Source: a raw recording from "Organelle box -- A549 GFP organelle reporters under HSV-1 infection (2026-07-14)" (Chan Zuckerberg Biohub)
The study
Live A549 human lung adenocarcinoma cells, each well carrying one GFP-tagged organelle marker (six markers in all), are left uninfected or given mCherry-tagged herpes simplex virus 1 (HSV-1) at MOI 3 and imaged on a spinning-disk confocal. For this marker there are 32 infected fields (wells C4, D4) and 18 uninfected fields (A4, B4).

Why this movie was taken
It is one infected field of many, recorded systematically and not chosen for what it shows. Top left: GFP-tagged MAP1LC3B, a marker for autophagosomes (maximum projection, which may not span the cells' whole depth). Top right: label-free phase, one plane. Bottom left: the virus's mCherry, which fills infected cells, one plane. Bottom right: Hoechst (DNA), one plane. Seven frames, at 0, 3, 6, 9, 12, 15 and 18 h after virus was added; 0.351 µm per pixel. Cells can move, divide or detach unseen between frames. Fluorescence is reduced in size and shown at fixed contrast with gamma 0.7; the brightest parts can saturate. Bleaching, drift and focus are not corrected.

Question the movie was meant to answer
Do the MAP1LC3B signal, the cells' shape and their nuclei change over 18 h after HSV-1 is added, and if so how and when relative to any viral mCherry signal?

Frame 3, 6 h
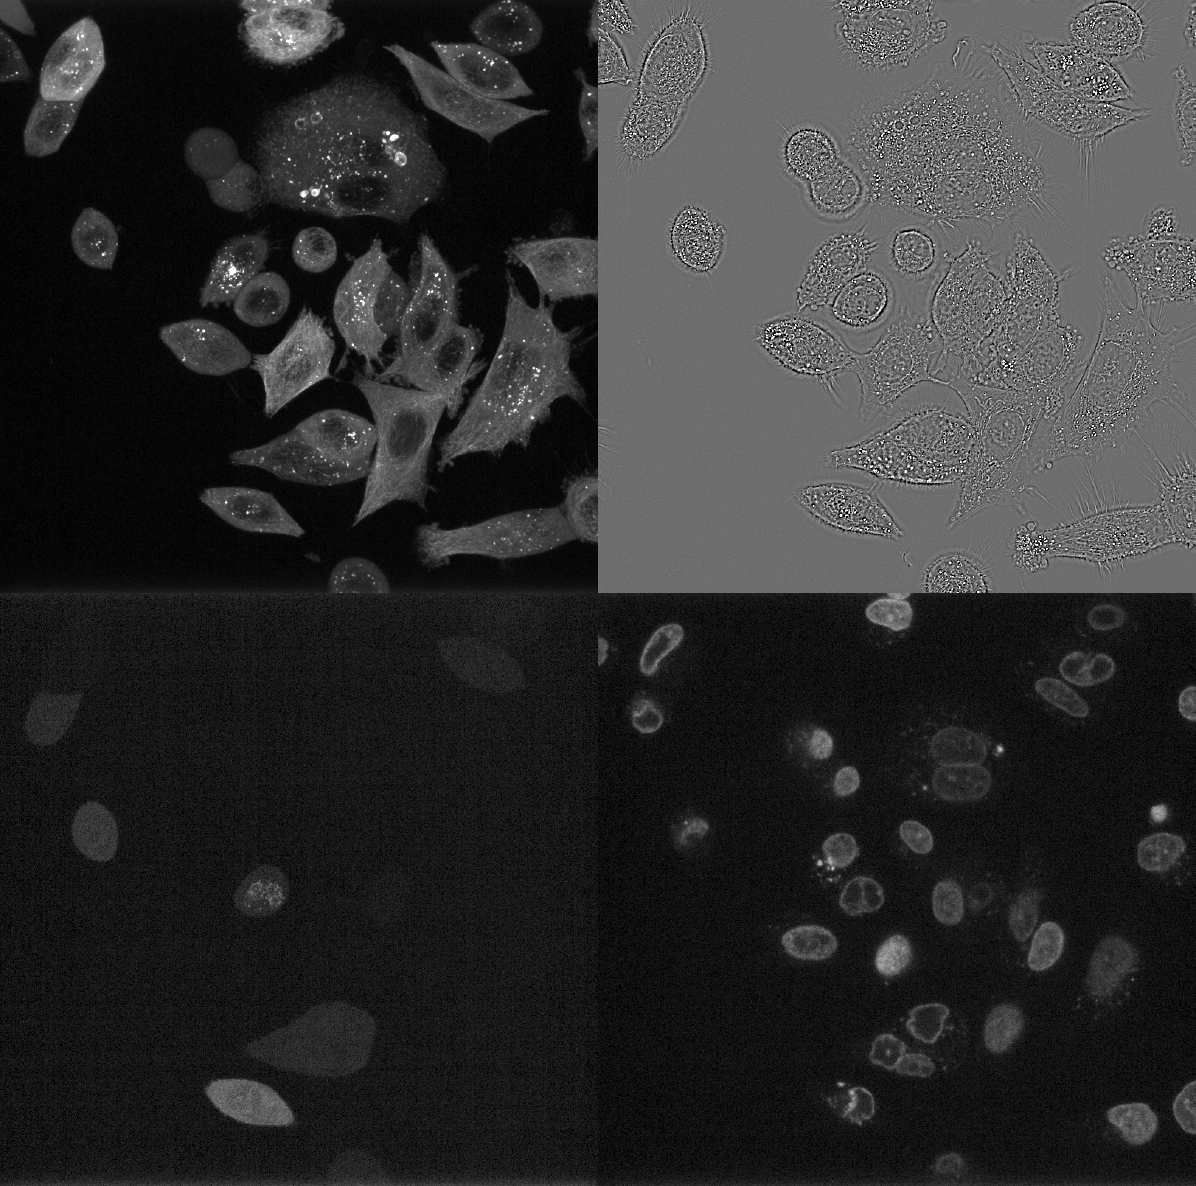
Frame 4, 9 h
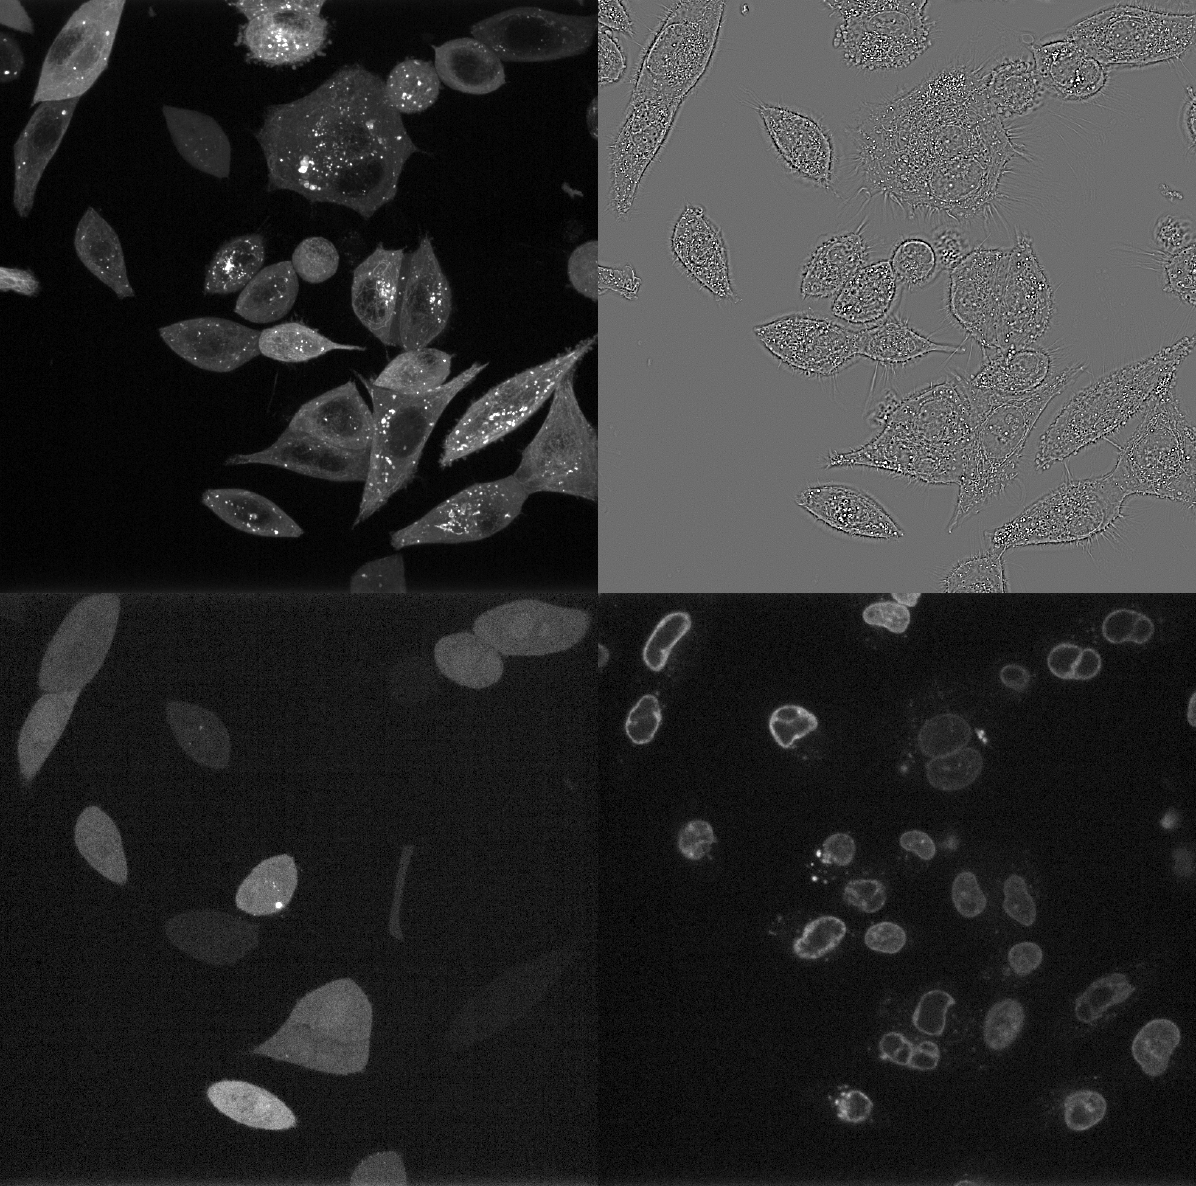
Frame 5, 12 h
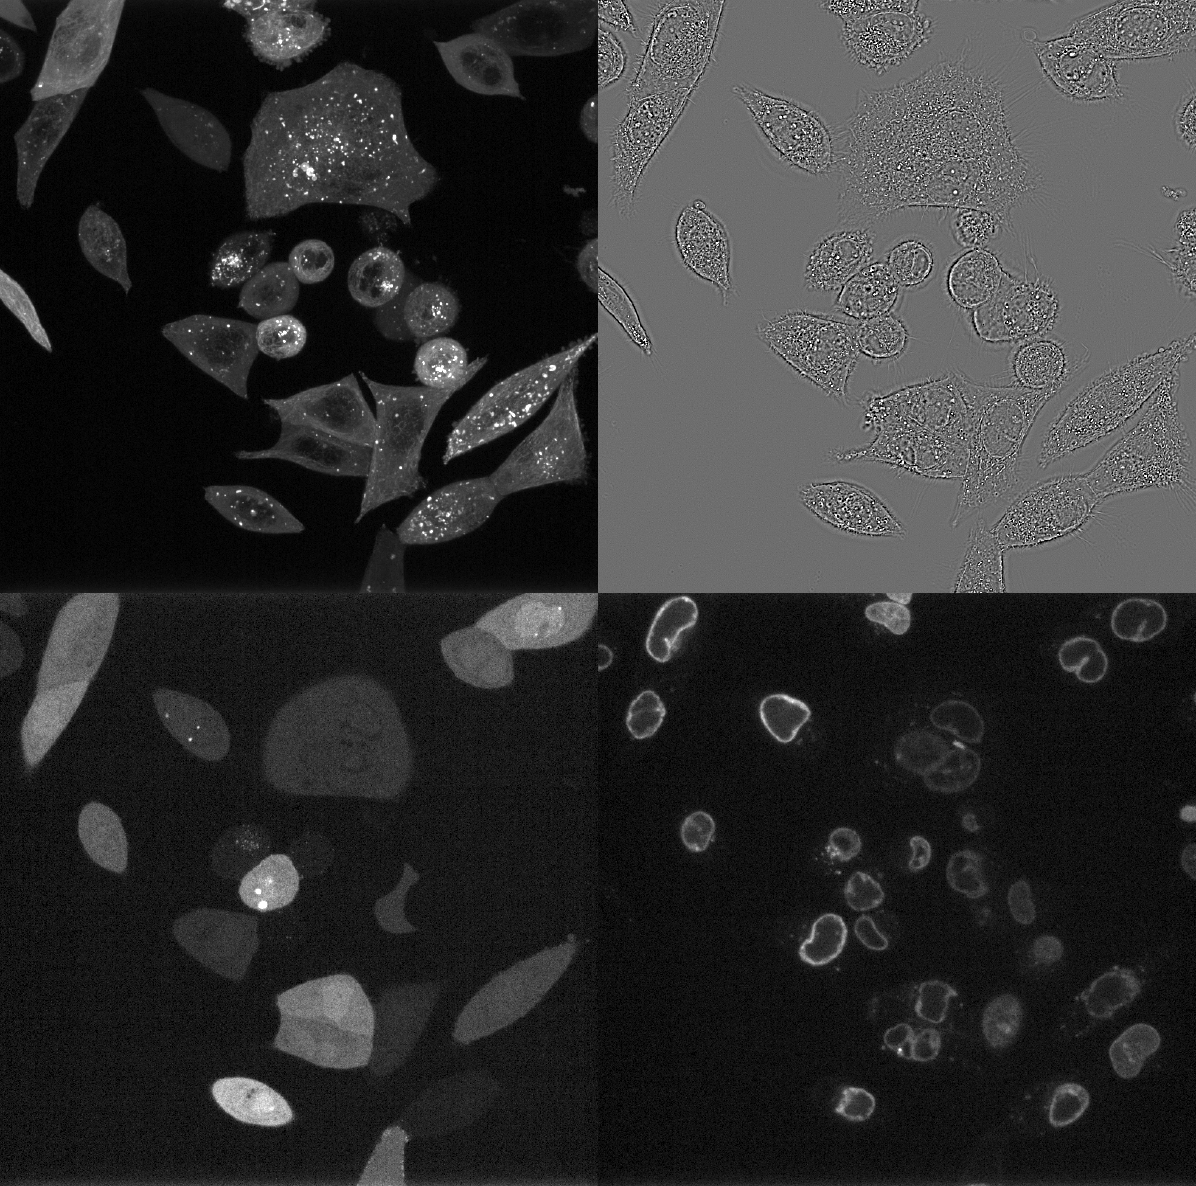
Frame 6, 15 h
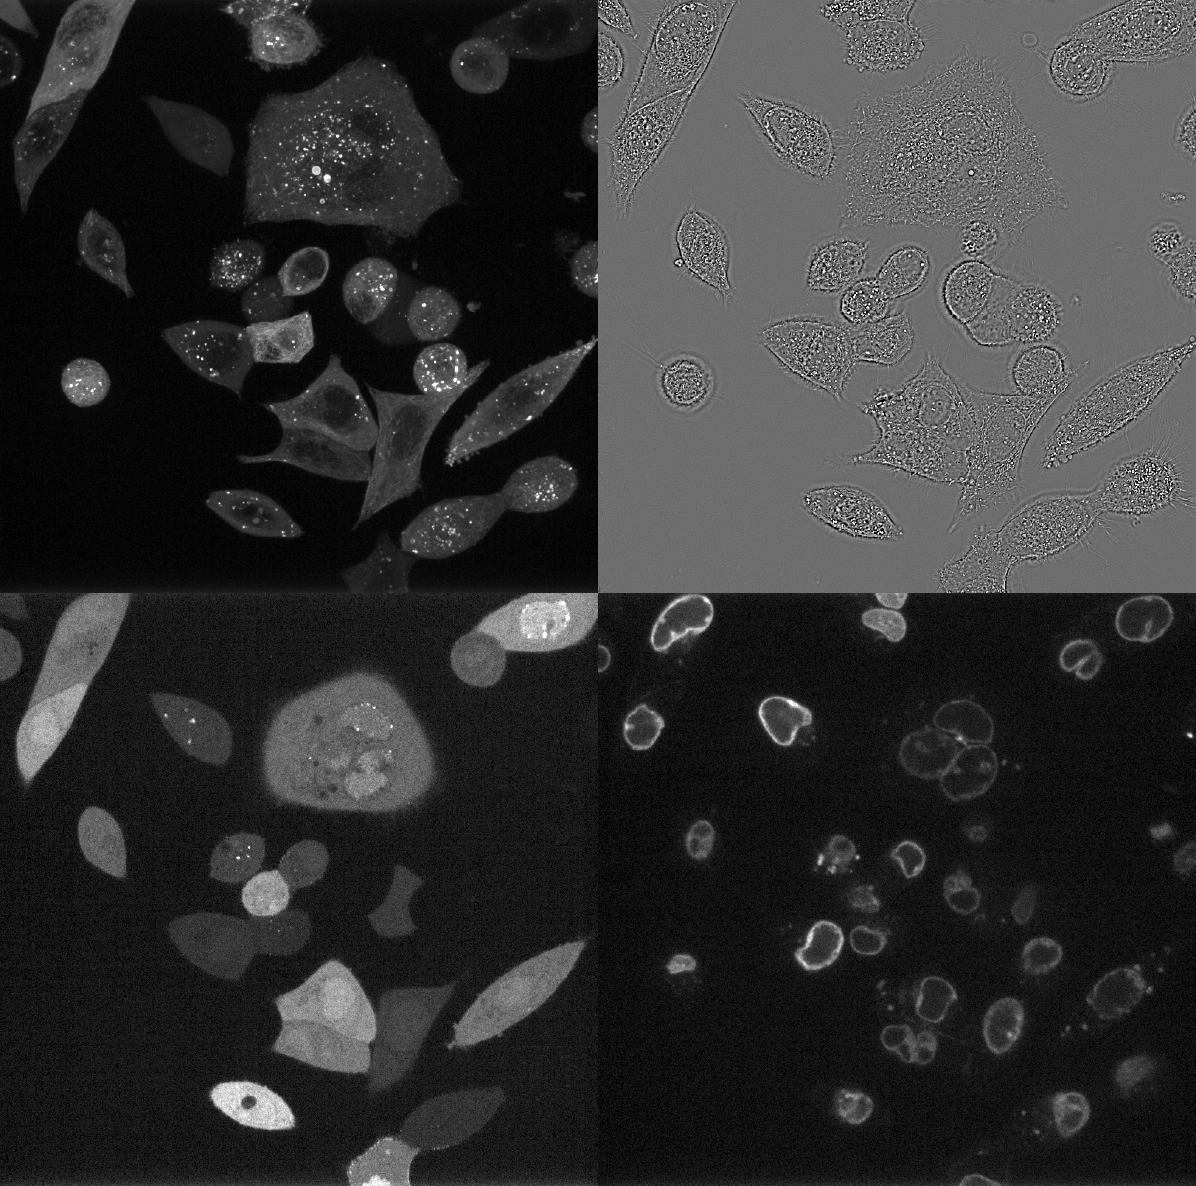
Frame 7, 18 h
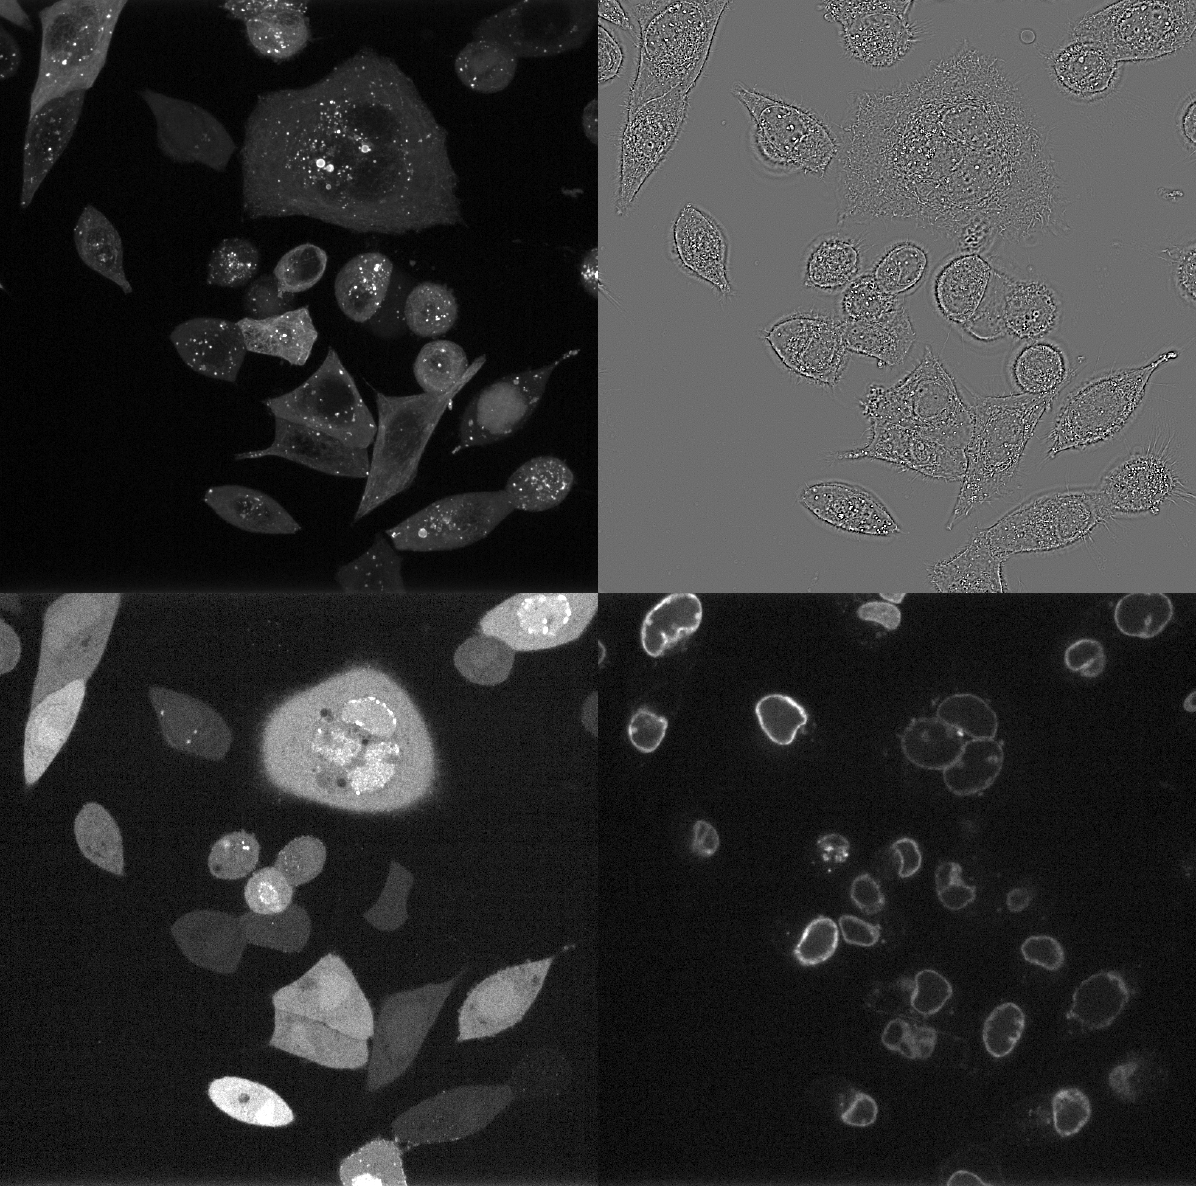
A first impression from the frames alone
Diffuse GFP-LC3B switches from excluded over the nucleus to concentrated there during late retraction. Seen: at 15 h the nuclear region is dimmer than the cytoplasm in LC3B. At 18 h it is a smooth bright body about four times brighter than the shrunken cytoplasm (earlier measurement), puncta are fewer, and the cell has drawn into a tail. The nuclear signal itself rises, so cytoplasmic thinning alone is not enough. Known: LC3 shuttles through the nucleus, and nuclear LC3 depends on its acetylation state. Inference: late infection or cell contraction may cause import or retention of soluble LC3, or leakage through a damaged envelope, which would remove LC3 from the autophagy pool. The main alternative is that a rounded-up nuclear region is thicker in the maximum projection. A retracting cell in another infected well reportedly does the same.

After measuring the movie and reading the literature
Autophagy protein concentrates in some late-infected nuclei
In four herpes-infected cells out of roughly 94 nuclei viewed, the autophagy protein LC3B went within 3-6 hours from dimmer to clearly brighter over the nucleus than in the cytoplasm; why it does so, and whether the virus or dying is responsible, is untested.

The decisive tests could not be run: optical sections, a free-GFP control, and retracting or dying uninfected cells. What follows is a checked observation with an untested cause.

Soluble GFP-LC3B is usually dimmer over the nucleus than in the cytoplasm (uninfected medians 0.30-0.52). In the named cell the ratio is 0.58 at 15 h and 3.7 at 18 h. The nucleus brightens 2.4-fold from 15 h, back to its 9-12 h level, while the cytoplasm falls 2.7-fold. The bright body fills the Hoechst rim. Two infected comparison cells do not change over the same last step, so bleaching or display scaling is not the cause. Puncta had mostly gone by 15 h, before the switch.

Of six candidates chosen by eye, four, one in each of four infected fields, go from below 1 to above 1.5 with nuclear signal up at least 1.8-fold (three within 3 h, C4_4 measured over 6 h). Two are weaker: one already stood at 1.2, and one reaches only 1.3, within the uninfected range. That is four to six of about 94 nuclei in the last infected frames, against 0 of 68 in two uninfected fields. With four cells this difference is not significant. All six are mCherry-positive, but so are 196 of 232 late measurements, so that says little. Most infected nuclei stay excluded.

Several measurements go against a simple reading. Summed projected GFP falls in all six cells (15-48%, against 5 and 14% in comparison cells), so cytoplasmic loss accompanies any import. Only three of six shrink clearly, so retraction is not required. The automatic screen missed two of the six, including the named cell, and flagged false cases.

Could the projection produce it? It could exaggerate it, because thin cytoplasm looks dim and the projection may not span the cell. It is unlikely to be the whole cause: a maximum does not add depth, nuclear signal rises, one round cell changes at constant area, and mCherry, a single plane, ends at 1.08-1.37.

Mechanism is inference. LC3 exchanges slowly and sits in complexes (PMC2843706); HSV-1 dilates nuclear pores late (PMC6584977). A failing envelope plus nuclear binding would fit, as would general dying. Withdrawal of LC3 from autophagy is untested.

The nearest paper opened, PMC12294389, reports antibody artefact and no nuclear GFP-LC3 at 6 hpi. Nuclear enrichment of EGFP-LC3 is itself known (PMC2843706). What is left as new is the late, live inversion in single infected cells, not found in ten open-access searches.

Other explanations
1. Projection or thickness, about 12%. For: GFP is a maximum projection and may miss depth; cytoplasm thinner than the axial blur looks dim; infected medians rise as cells round. Against: a maximum does not add depth; ring mCherry (one plane) does not dim in step; the D4_15 round cell changes at 2391 to 2372 px. It can exaggerate the ratio and cannot be excluded without stacks.
2. Cytosolic GFP lost by membrane rupture, about 12%, or by degradation, possible in part. For: summed GFP falls in 6 of 6. Against loss alone: nuclear signal rises at least 1.8x in 4 of 6; mCherry is kept. mCherry is not proven to be a size-matched free tracer.
3. Free GFP cleaved from LC3, about 8%. Free EGFP is evenly distributed (PMC2843706), so it does not reach about 3 alone.
4. General dying-cell effect, neither LC3- nor virus-specific, about 40%; overlaps with the preferred mechanism; untested.
5. Microtubule loss: HSV-1 ICP0 dismantles microtubules (PMC2882321, abstract only), but nocodazole left the ratio unchanged in COS-7 and lowered it in HeLa (PMC2843706). Insufficient alone.
6. RNA-linked relocation, about 10%, a lead only (PMC8931120, PMC6203436).

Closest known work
Nearest, opened by passages: PMC12294389. Same virus and protein: polyclonal LC3B antibodies give false nuclear staining, and a GFP-LC3 plasmid gave no nuclear signal at 6 hpi (MOI 40, HOG cells, fixed). Left as new: a late (15-18 h), live GFP-LC3B inversion in individual A549 cells. It does not contradict that paper, which looked earlier.
PMC2843706 (opened): EGFP-LC3 is about 1.8-fold enriched in COS-7/HeLa nuclei at steady state and exchanges slowly. Nuclear enrichment itself is therefore known; the abrupt inversion and infection are what differ.
PMC13622259 (preprint, passages): stretch or leptomycin B raises nuclear LC3 in trabecular meshwork cells; no virus, 24 h.
PMC6584977 (passages): HSV-1 dilates nuclear pores, 12-16 hpi; Vero cells, no LC3.
PMC8931120 (passages): LC3B binds RNA and is largely cytoplasmic.
PMC6203436 (passages): mRNA decay moves RNA-binding proteins to the nucleus; no LC3 passage returned.
PMC2882321: abstract only.

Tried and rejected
A check failed and a check returned nothing; neither is used. A check ratios (up to about 16) are invalid because dark background entered rings around small cells; only its nucleus counts are used.
A check (mCherry-masked) is mixed evidence. It independently flags D4_12 top, D4_15 tailed, C4_4 right and C4_5 top, but missed the named cell and the D4_15 round cell, and also flags false hits with puncta over the nucleus. 9 of 196 late mCherry-positive measurements exceed 1.5, not all true cases; field medians are 0.62-0.86, so most infected nuclei stay excluded. Values above 1.5 also occur in infected-field mCherry-negative nuclei (up to 3.52), including at 0-3 h (5 of 211); these were not individually checked. Uninfected: 0 of 417 mCherry-negative measurements (repeat frames) above 1.5, maximum 1.46, including flat dim cells with steady nuclear signal.
Rate: 6 of about 94 segmented nuclei in last infected frames (4 of 94 strict) against 0 of 68 uninfected. By hand, one-sided Fisher for 6 is about 0.04; for 4 it does not reach 0.05. Cells were chosen after the fact and fields are not independent, so this is not proof of infection dependence.
Withdrawn from my first draft: 'equally retracted neighbours stay excluded' (retraction was not matched), and the general 6-9 h delay. mCherry onset was traced only in the named cell (none at 6 h, faint at 9 h, switched at 18 h).

